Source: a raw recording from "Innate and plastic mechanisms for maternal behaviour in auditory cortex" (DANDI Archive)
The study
Pup-naive virgin female mice can learn to retrieve isolated, calling pups while co-housed with a mother and litter. The authors imaged calcium in excitatory or inhibitory neurons of auditory cortex while playing tones, pup calls and altered calls, to ask how much sensitivity to pup calls is innate and how experience and oxytocin shape it.

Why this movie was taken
It is a baseline recording from virgin mouse NV41 (C57BL/6) before co-housing, one of a collection made across mice, stages and sound sets. Two-photon imaging in vivo of a calcium indicator (type not recorded) in inhibitory neurons; a cell brightens as calcium rises with firing. Pitch-shifted versions of a pup call were played; the session name suggests call 61f, listed as a prototype, shifted by 3, 6 and 9 semitones (our reading). Sound times are not stored, so brightening cannot be tied to a sound. One grey panel, 58.62 s, 230 frames about 0.26 s apart, from raw frames 535-768 of 980. Each frame is a running mean of 5 (1.3 s), slightly smoothed, so brief events are blurred in time; fine flicker is photon noise. Fixed contrast; no motion or bleaching correction; scale not recorded; the excerpt was not chosen for content and may be uneventful.

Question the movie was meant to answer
Do inhibitory neurons in a naive female's auditory cortex change in brightness while pitch-shifted pup calls are played, and if so which cells and how?

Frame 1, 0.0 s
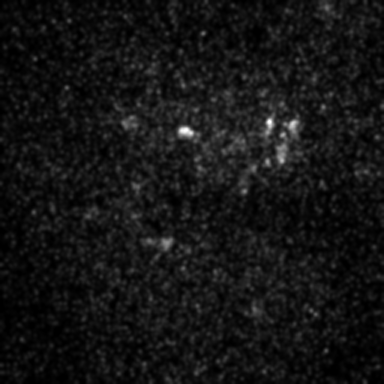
This is a local inhibitory network in the auditory cortex of a living virgin female who has not yet lived with pups. Only inhibitory neurons carry the calcium indicator, so the sparse bright bodies fit a minority population, and the dark space between them is probably filled by unlabelled excitatory cells, glia and vessels. When an interneuron fires, voltage-gated channels admit calcium, the indicator brightens, and the signal fades over roughly a second or more as calcium is pumped out. Known from other work, these cells release GABA onto excitatory neurons and each other, shaping how sharply and how broadly cortex responds to sound. Pitch-shifting a pup call asks how much deviation from the prototype they tolerate before experience has acted.

At the start, one compact cell is brightest, and a cluster of several bodies lies to one side of it, with a faint, beaded trail leading away that may be neurites or out-of-focus cells. A dimmer pair sits apart, and a few others barely clear the photon noise. A single frame cannot separate firing from high resting calcium, heavy indicator expression or an overfilled cell, so these brightnesses are only a baseline; rises and falls within each cell will be the evidence of activity.

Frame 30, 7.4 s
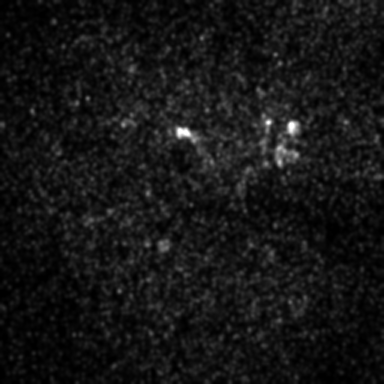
One interneuron in the cluster has probably fired a burst. The rounded cell, on the side farthest from the steady bright cell, stays moderate for about 2.6 s, roughly doubles by 4.9-5.1 s and is still above its start at 7.4 s. The slow decline fits calcium being cleared, perhaps with continued spiking. Its neighbours follow other time courses, which argues against a shift in focus: the cell just below it brightens briefly near 3.8 s, and a faint cell, far across the field, rises over roughly 1.3-2.8 s, holds to about 4.4 s and fades by 5.9 s.

A different, shared change closes the interval. Between about 6.1 and 7.4 s the brightest cell at the start, level until then, rises by about a quarter as a faint process lights up off it, probably a dendrite. A side arm next to the lower cell roughly doubles, and the haze of fine neurites lifts slightly. This fits a weak input reaching several cells together. A sound could be its source, but a single event cannot show that.

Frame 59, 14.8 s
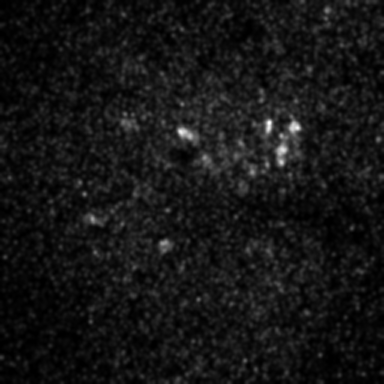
The interneurons are active at different times rather than as one group. The brightening shared by the steady bright cell and the side arm peaks near 7.2-7.4 s and is over by about 8.5 s. As it fades, the cell just below the rounded one flares, peaking at 8.7 s at nearly twice its earlier level and falling back by about 10.3 s, as expected of a short burst whose calcium is quickly cleared. The rounded cell, still raised from its earlier burst, climbs again from about 7.4 s to a peak near 10.0 s and is back at its starting level by 12.6 s, so it probably fired a second time before calcium had cleared. Far across the field, a cell hardly visible at 7.4 s emerges from about 10 s, stays bright from 11 to 14 s and is fading by 14.8 s.

The tissue slides sideways near 9.7 s by only a small fraction of a soma's width, so some change of depth is possible, but the separate time courses of these three cells are better explained by firing. The steady cell brightens once more near 10.8 s. The offsets could reflect delayed responses to one input, different sound preferences or spontaneous activity.

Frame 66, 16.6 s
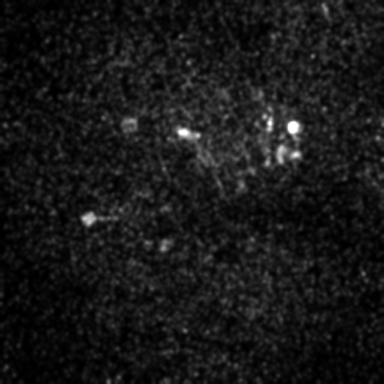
Several interneurons and their neurites have begun to brighten together, probably because a shared input is driving them to fire. The rounded and far cells start first, from about 15.6 s, and by 16.6 s they stand at about one and a half and two and a half times their level at 14.8 s; the far cell's soma sharpens and a straight process, probably its dendrite, lights up with it. In the last half second the side arm by the lower cell more than doubles, fine neurites emerge below the steady bright cell, and the haze between the cells starts to lift. Voltage-gated channels admit calcium into dendrites as well as somata, so neurites appearing alongside brightening somata fit activity.

The cells keep their places, and little is lost as the new structures appear, whereas a change of depth should trade some structures for others. The isolated cell below the far one does not join in, so the brightening is not uniform, and some movement in depth cannot be excluded. Because the rounded and far cells lead the general rise by about half a second or more, they may have had a start of their own.

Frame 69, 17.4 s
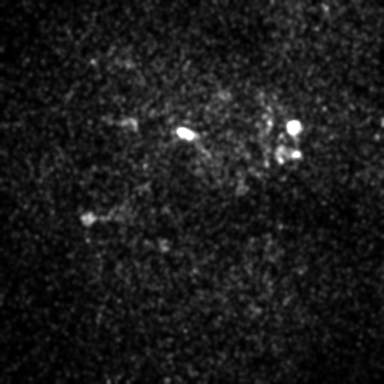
The local inhibitory network is answering together, probably to a shared, perhaps sound-driven, input. The haze of fine neurites across the field peaks at 17.4 s, about a fifth above its level before the event. The steady bright cell, now a full oval, nearly doubles from 16.1 s, the side arm by the lower cell reaches several times its usual level, and the rounded and ring-shaped cells climb with them. Regions that brighten outnumber those that dim by about nine to one, which is what added calcium would do; reslicing at another depth should lose about as much as it gains. Known from visual cortex, such neuropil signal reflects pooled activity in many processes and follows a stimulus more reliably than single somata do (PMC5519560).

Not everything rises: the far cell dims slightly after its early peak, and the long neurites below the steady cell fade to one short process, probably its proximal dendrite. A small movement in depth may contribute to those details. A weaker shared brightening passed about 10 s earlier, near 7.2 s, so the input may be a repeating one.

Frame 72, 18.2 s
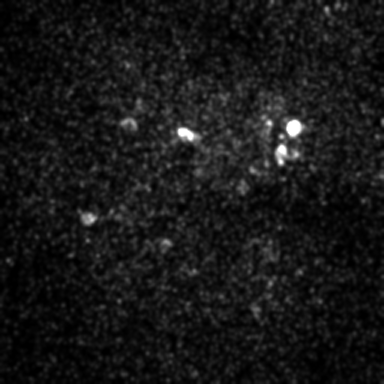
The shared response is already fading in the neurites while somata in the cluster still carry raised calcium. Over 0.8 s the haze of fine processes loses more than half of its rise, the side arm drops to about half, and the far cell's straight process and the steady bright cell's short dendrite fade. Thin processes have a large surface for their volume and usually clear calcium faster than somata, which would give this order.

The lower cell does the opposite, brightening by about a quarter as the arm beside it dims. It also flared about a second and a half after the weaker shared event near 7.2 s, so it may respond with a delay, through slower or indirect input. The opposite courses suggest that the arm belongs to another cell, or to a dendrite with its own timing. The rounded cell creeps up further and widens, although its display is near saturation and hides any early decay. The small cell beyond the steady one returns to a thin arch, perhaps cytoplasm capping an unlabelled nucleus; a slight change of depth could help to redraw it.

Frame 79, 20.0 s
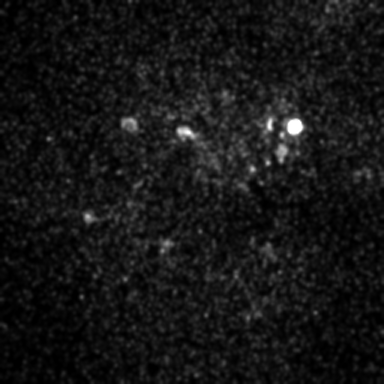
The shared response has run its course in most interneurons, but the rounded cell holds its calcium far longer. The haze of neurites is back near its earlier level by about 18.9 s, the steady bright cell falls by nearly a third, and the far cell dims, all as expected of calcium being cleared. The lower cell falls from its peak near 18.3 s to little over half by 20.0 s, a decay that fits one short burst. The side arm has gone by about 18.9 s.

The rounded cell stays near display saturation throughout, now over 4 s after its rise began. Since its neighbours have decayed, sustained spiking is the likeliest reason, though clipping hides small changes. The small cell beyond the steady bright one also stays raised, and its thin arch closes by 19.5 s into a nearly complete ring with a dim centre, which strengthens the reading of indicator-filled cytoplasm around an unlabelled nucleus. Spots beside the rounded cell sharpen, one into a short sliver; these may be neurite segments, and a small movement in depth could explain them.

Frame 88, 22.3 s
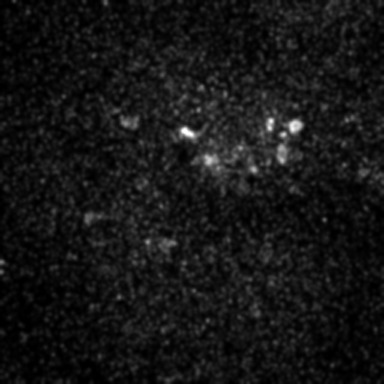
The rounded interneuron is finally losing signal, probably as calcium clears from its soma after several seconds of sustained firing. It stays saturated to about 21.0 s, shrinks by 21.5 s, and by 22.3 s has a slightly dimmer centre. That centre may be an unlabelled nucleus that clipping had hidden, which would keep the plane inside the soma and favour a real fall in calcium. The ring-shaped cell, which had also outlasted the shared response, opens into a cup and dims over the same last half second.

The tissue may also be starting to move, since the rounded cell's outline becomes less regular at the end, the sliver beside it splits into two beads and the steady bright cell narrows to an intense rod with a thin, curved process, probably a neurite. Between that cell and the cluster, oblique streaks at 20.5-20.7 s give way to a diffuse patch with a brighter core, about twice as bright by 22.3 s. It could be a soma or a tuft of neurites entering the plane, or local activity in neurites; the lower cell, close by, shows no matching rise.

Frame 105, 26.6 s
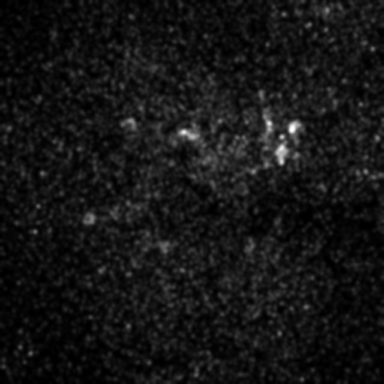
The cortex is probably still drifting in depth, and the cluster's neurites are now tilting into the plane. The two beads beside the rounded interneuron keep their place to about 25.9 s, then join into a long thin process by 26.6 s, so they were probably stretches of one dendrite cut across rather than separate cells.

The rounded cell drops sharply by 23.0 s, stays dim at 23.8 s, then recovers from 24.6 s as a lopsided crescent. The lower cell narrows and beads during the same dip, then broadens and brightens. My earlier reading of calcium clearance in the rounded cell is therefore weaker: a plane leaving and re-entering its soma explains the dip and new shape, although renewed firing could add to the recovery.

The steady bright cell bends into an arch and dims after about 25.1 s, as expected if its edge is being cut. The diffuse patch fades without forming a clear soma, and faint links toward the steady cell suggest that it may include that cell's neurites.

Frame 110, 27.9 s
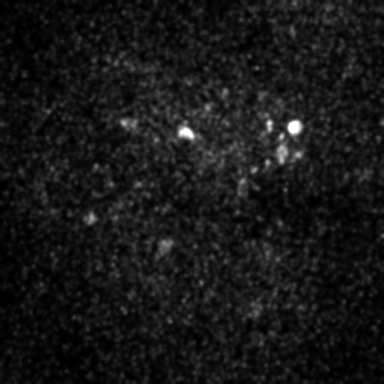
The inhibitory network is answering together again, and the timing now points to a repeated sound. The haze of fine neurites rises from about 26.9 s to a peak near 27.7 s, about a tenth above its level before. The steady bright cell gains over two thirds as it thickens from a thin arch into a wedge, the rounded cell grows from a crescent into a saturated disc, the side arm by the lower cell returns, and the ring-shaped cell brightens. Similar shared rises peaked near 7.2 and 17.4 s, so they recur about every 10.2 s. Drift in depth or spontaneous firing would hardly keep such a schedule, while a sound played at a fixed interval would. Sound times are not stored, so this is an inference.

The lower cell does not share the first rise and dims slightly. The long dendrite beside the rounded cell fades to a short beaded stretch, so the tissue may have moved a little as well. In other work, sounds make mice twitch or whisk (PMC13326863), so a small movement could itself follow the sound.

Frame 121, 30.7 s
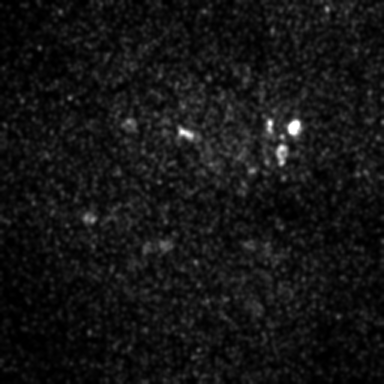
The lower interneuron of the cluster has probably fired a short burst, as a delayed part of the shared response. It starts as a dim oval with a dark centre, brightens by 28.4 s, peaks near 29.3 s and falls back to a similar dark-centred oval by 30.7 s. The peak comes about 1.6 s after the neurite haze peaked. The same cell flared about 1.5 s after the shared rise near 7.2 s and about 0.9 s after that at 17.4 s, so a late response, perhaps through slower or indirect input, is becoming a pattern. Its return to nearly the same outline, with the adjoining beads staying in place, fits calcium entering and being cleared from one soma. The dark centre is probably its nucleus, hidden at the peak by the bright signal.

The early responders are recovering meanwhile: the haze is back to its usual level by 28.7 s, the side arm has gone, and the steady bright cell dims by about a third as it thins to a rod. The rounded cell keeps climbing to about 29.9 s before it begins to fall, so its calcium again outlasts the shared rise. The ring-shaped cell peaks at about 28.9 s and fades.

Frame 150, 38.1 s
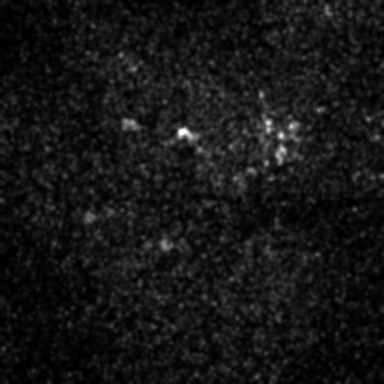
The rounded interneuron has lost most of its signal, probably because sustained calcium is clearing at last. Its decline is not smooth: it falls by 31.7 s, recovers in part near 32.8 s, when the far cell also peaks, then drops steeply to a faint, patchy remnant by 35 s. The lower cell brightens again near 36.1 s while the rounded cell stays dim for several seconds, so a brief change of depth cannot explain the whole loss, although its fragmented outline leaves some defocus possible.

At the end a weaker shared response arrives on the same 10.2 s schedule. From about 36.9 s to 37.9 s the neurite haze rises by about 6%, the steady bright cell gains over a third and returns as an arch with thin processes, and the ring-shaped cell roughly doubles. The rounded cell, the strongest responder at the two previous events, barely lifts, and the side arm does not appear. Whether this sound was a less effective one, or the rounded cell was less excitable, cannot be told. The beads beside it line up toward a more distant spot, as one dendrite tilting into the plane would.

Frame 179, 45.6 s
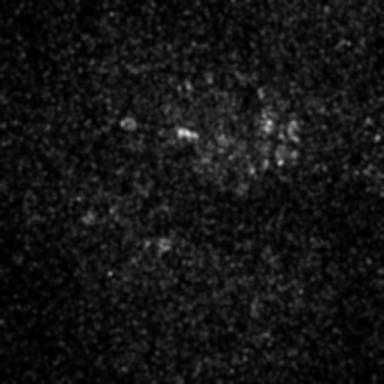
The interneurons are mostly quiet over these 7.5 s, as the last weak shared response dies away and no other follows. The steady bright cell sinks from an arch into a dimmer rod, and the haze of fine neurites stays flat, as expected between sounds about 10 s apart. The lower cell is slightly raised near 38.7 s and the rounded cell near 39.4 s, about one and one and a half seconds after the haze peaked, so both may have given a faint late response. A small rise in the lower cell near 43.8 s is close to the noise. By 45.6 s the rounded cell is a dim, curved rim and the lower cell a faint, dark-centred body with one bright edge spot, as expected of cytoplasm around unlabelled nuclei at low calcium.

Some slow drift in depth is still likely: a trailing neurite is clearest near 40-42 s and then fades, and the small cell beyond the steady one closes into a ring. That ring resembles the view near 20 s, when the rounded cell was saturated, so its calcium really seems to have fallen. Bleaching could add to the dimming, but the earlier steep drop argues against bleaching alone. The faint haze between the steady cell and the cluster is probably out-of-focus neurites.

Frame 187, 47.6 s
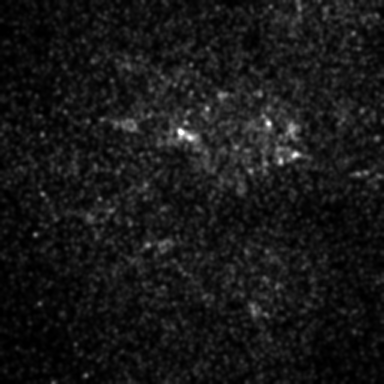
A new shared response has begun on the 10.2 s schedule, and the neurites show it first. From about 47.1 s the haze of fine processes rises, and by 47.6 s it is more than a tenth up. The side arm by the lower cell more than doubles into a bright, tapering shape, the steady bright cell gains about a third, and the small ring-shaped cell shows a thin process on its side away from it, probably a dendrite filling with calcium. A short streak appears beyond the side arm, roughly in line, perhaps a farther stretch of the same process, though no link is visible. Far more of the field brightens than dims and the cells do not slide sideways, so calcium entry explains this better than a new depth.

The rounded cell has hardly joined in, changing from a curved rim into a dim, patchy spot, and the lower cell's body is little brighter. The arm leads both, as at earlier events, so it is probably either a dendrite receiving the input directly or a part of another, faster cell. The beads beside the rounded cell condense into one spot, which a slight tilt of the tissue would produce.

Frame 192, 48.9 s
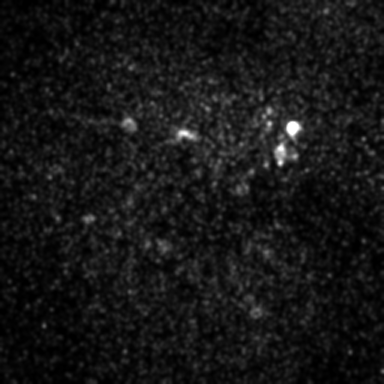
The rounded interneuron has joined the shared response about half a second late and probably fired strongly. The haze of neurites peaks near 48.1-48.2 s, the side arm by the lower cell holds its brightness from 47.6 to 48.4 s, and the steady bright cell peaks near 48.4 s. The rounded cell, at low signal for more than 10 s, gains a compact core by 47.9 s and is a saturated disc by 48.9 s, well over twice its level at 47.6 s, with a short taper toward the lower cell that may be its proximal dendrite. The lower cell's body doubles over the same second, and both are at their brightest as the haze, the arm and the steady cell fall away.

This order, neurites first and these two somata last, fits input arriving on dendrites and spiking building up over several hundred milliseconds, although the 1.3 s averaging blurs exact delays. The same cells brightened strongly at the events near 17.4 and 27.7 s, so a repeated sound is a likely driver. The return of the rounded cell also rules out permanent bleaching as the cause of its earlier loss. A small movement triggered by the sound could add to the changes in outline.

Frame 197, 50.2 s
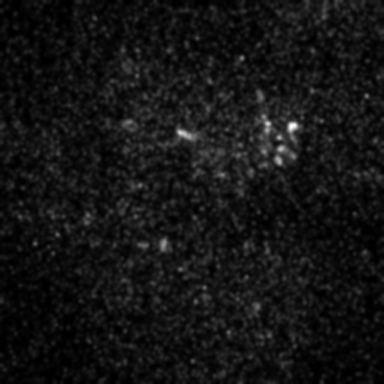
The shared response is ending, and calcium is probably being cleared from all its participants together. The rounded cell keeps its disc to about 49.4 s, then halves to a smaller bright core with a thin tail, perhaps its proximal dendrite, by 50.2 s. The lower cell loses about half its signal and breaks into lobes and beads as its cytoplasm dims. The steady bright cell is back to a faint rod by 49.7 s, the small cell beyond it fades to a faint ring, the side arm has gone, and the haze of neurites is at its level from before. A common decline after a common rise is what calcium clearance would produce, and it needs no new depth.

The rounded cell's fall is much faster than after the event near 17.4 s, when it stayed saturated for almost 4 s, so it probably fired a shorter burst this time. At 50.2 s it is still brighter than the dim rim at 45.6 s, when the steady cell and the ring looked much the same. Beads beside it stretch toward a more distant spot, as a dendrite tilting slightly into the plane would.

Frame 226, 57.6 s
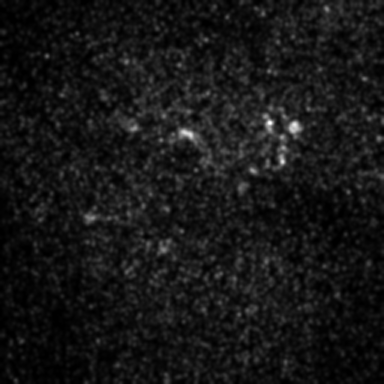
The rounded interneuron probably fired a modest burst of its own, without the rest of the network. Its soma is dim to about 53.0 s, brightens from 53.2 s to about twice that level at 55.0-55.3 s, and has dropped by 56.3 s. This comes about 7 s after the shared response at 48.1 s, off the 10.2 s schedule, and the haze of neurites and the steady bright cell hardly change, so it is more likely spontaneous, or a response to something unrecorded, than a response to the repeating sound. The lower cell does not rise with it and looks like a diffuse streak. The small ring-shaped cell does fill in at 54.5-55.5 s, so a slight change of depth could explain part of the flare.

As the interval ends, the haze is beginning to lift again and the rounded cell is a full disc but not saturated. Compared with the similarly full disc at 48.9 s, this suggests lower calcium rather than a missed soma. Slow drift may explain much of the rest: the steady cell's rod bends into an arch trailing a thin process, probably a neurite, and the lower cell narrows to a beaded chain. The far cell brightens from about 56.3 s and regains its straight process.

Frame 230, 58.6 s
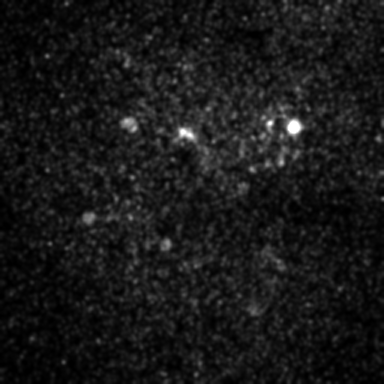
The inhibitory network is answering together once more, about 10.2 s after the response at 48.1 s, and the rounded interneuron is firing strongly with it. Over this second the haze of neurites goes on rising, to about 15% above its level before the event, and it is still rising when the clip ends. The rounded cell, already a disc, nearly doubles and reaches saturation by 58.4-58.6 s. The steady bright cell gains almost half as its arch thickens into two lobes, the small ring-shaped cell more than doubles and fills into a rounded body, and the far cell brightens as its straight process breaks into faint specks. So many gains with few losses fit calcium entry better than a return to an earlier depth, although a slight movement may have helped to redraw outlines.

The lower cell is the exception, dimming as a beaded chain. Its response has lagged the others by about a second, so the clip may end before it would appear. The side arm only begins to brighten.

Across the excerpt the shared rises come at a steady 10.2 s, so sound is a likely cause, but which version of the call was played each time is unknown.

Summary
Sparse inhibitory neurons carry the indicator here. Firing should admit calcium and brighten each soma and its neurites until the calcium is cleared. Known from other work, their GABA shapes how cortex responds to sound.

The main event is a shared brightening that recurs about every 10.2 s, peaking near 7.2, 17.4, 27.7, 37.9 and 48.1 s and still rising at 58.6 s. The haze of fine neurites rises by roughly 3, 21, 10, 6, 18 and 15% in turn. The steady bright cell brightens every time. The side arm joins early at 7.2, 17.4, 27.7 and 48.1 s. The rounded cell rises strongly around 17.4, 27.7, 48.1 and 58.6 s and barely at 37.9 s, and often outlasts the others. The lower cell flares about 1-1.5 s later, near 8.7, 18.2, 29.3 and 48.9 s.

Other activity is off this schedule: the rounded cell rises near 5 and 55 s, and the far cell is bright from 11 to 14 s. The rounded cell is dim from about 35 to 47.6 s. The tissue probably drifts a little in depth, most plausibly near 22.5-24 s, but sideways shifts are small and absent at the shared rises, when far more of the field brightens than dims.

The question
Probably yes. Sound times are not stored, but the fixed interval is hard to explain without a repeated stimulus. In recordings from two other naive females played pitch-shifted calls, field-wide rises peak at the same point of the same 40-frame cycle, counted from the start of each raw file. Three recordings with tempo-changed or prototypical calls do not show that clear beat, so a fault common to all recordings is unlikely. The steady bright cell is the most consistent responder, the rounded cell the strongest and most variable, the side arm early and selective, and the lower cell late. The ring-shaped cell rises at most events after the first. The isolated cell shows no consistent response. What remains open is which pitch shift was played each time and how much of the response is to sound itself: sounds also evoke small, stereotyped body movements in mice (PMC9905016), and whisking modulates some auditory cortical neurons (PMC13326863).

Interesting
1. The shared rises run weak, strong, medium, weak, strong, medium. In one of the other mice the same positions in the cycle are strong and medium or weak in the same order; in the third the strong position matches but the others do not. Three shifts of 3, 6 and 9 semitones played in rotation, one driving this cortex best, would explain this. My confidence is moderate for a cycle of three, low for its identity. Aligning all 980 frames to the sound log would test it.

2. The neurite haze, steady cell and side arm lead, while the lower cell follows by about a second. Different interneuron classes, or feedforward followed by recurrent input, could give this order. My confidence in the delay is moderate, in its cause low. Faster imaging without averaging, with cell-type markers, would test it.

3. The rounded cell's response lasts about 6 s at 17.4 s but about 2 s at 48.1 s, and nearly vanishes at 37.9 s. Arousal or movement may set its gain on top of sound. My confidence is low. Pupil, whisker and running records, with a calcium-insensitive marker to exclude depth changes, would test it.

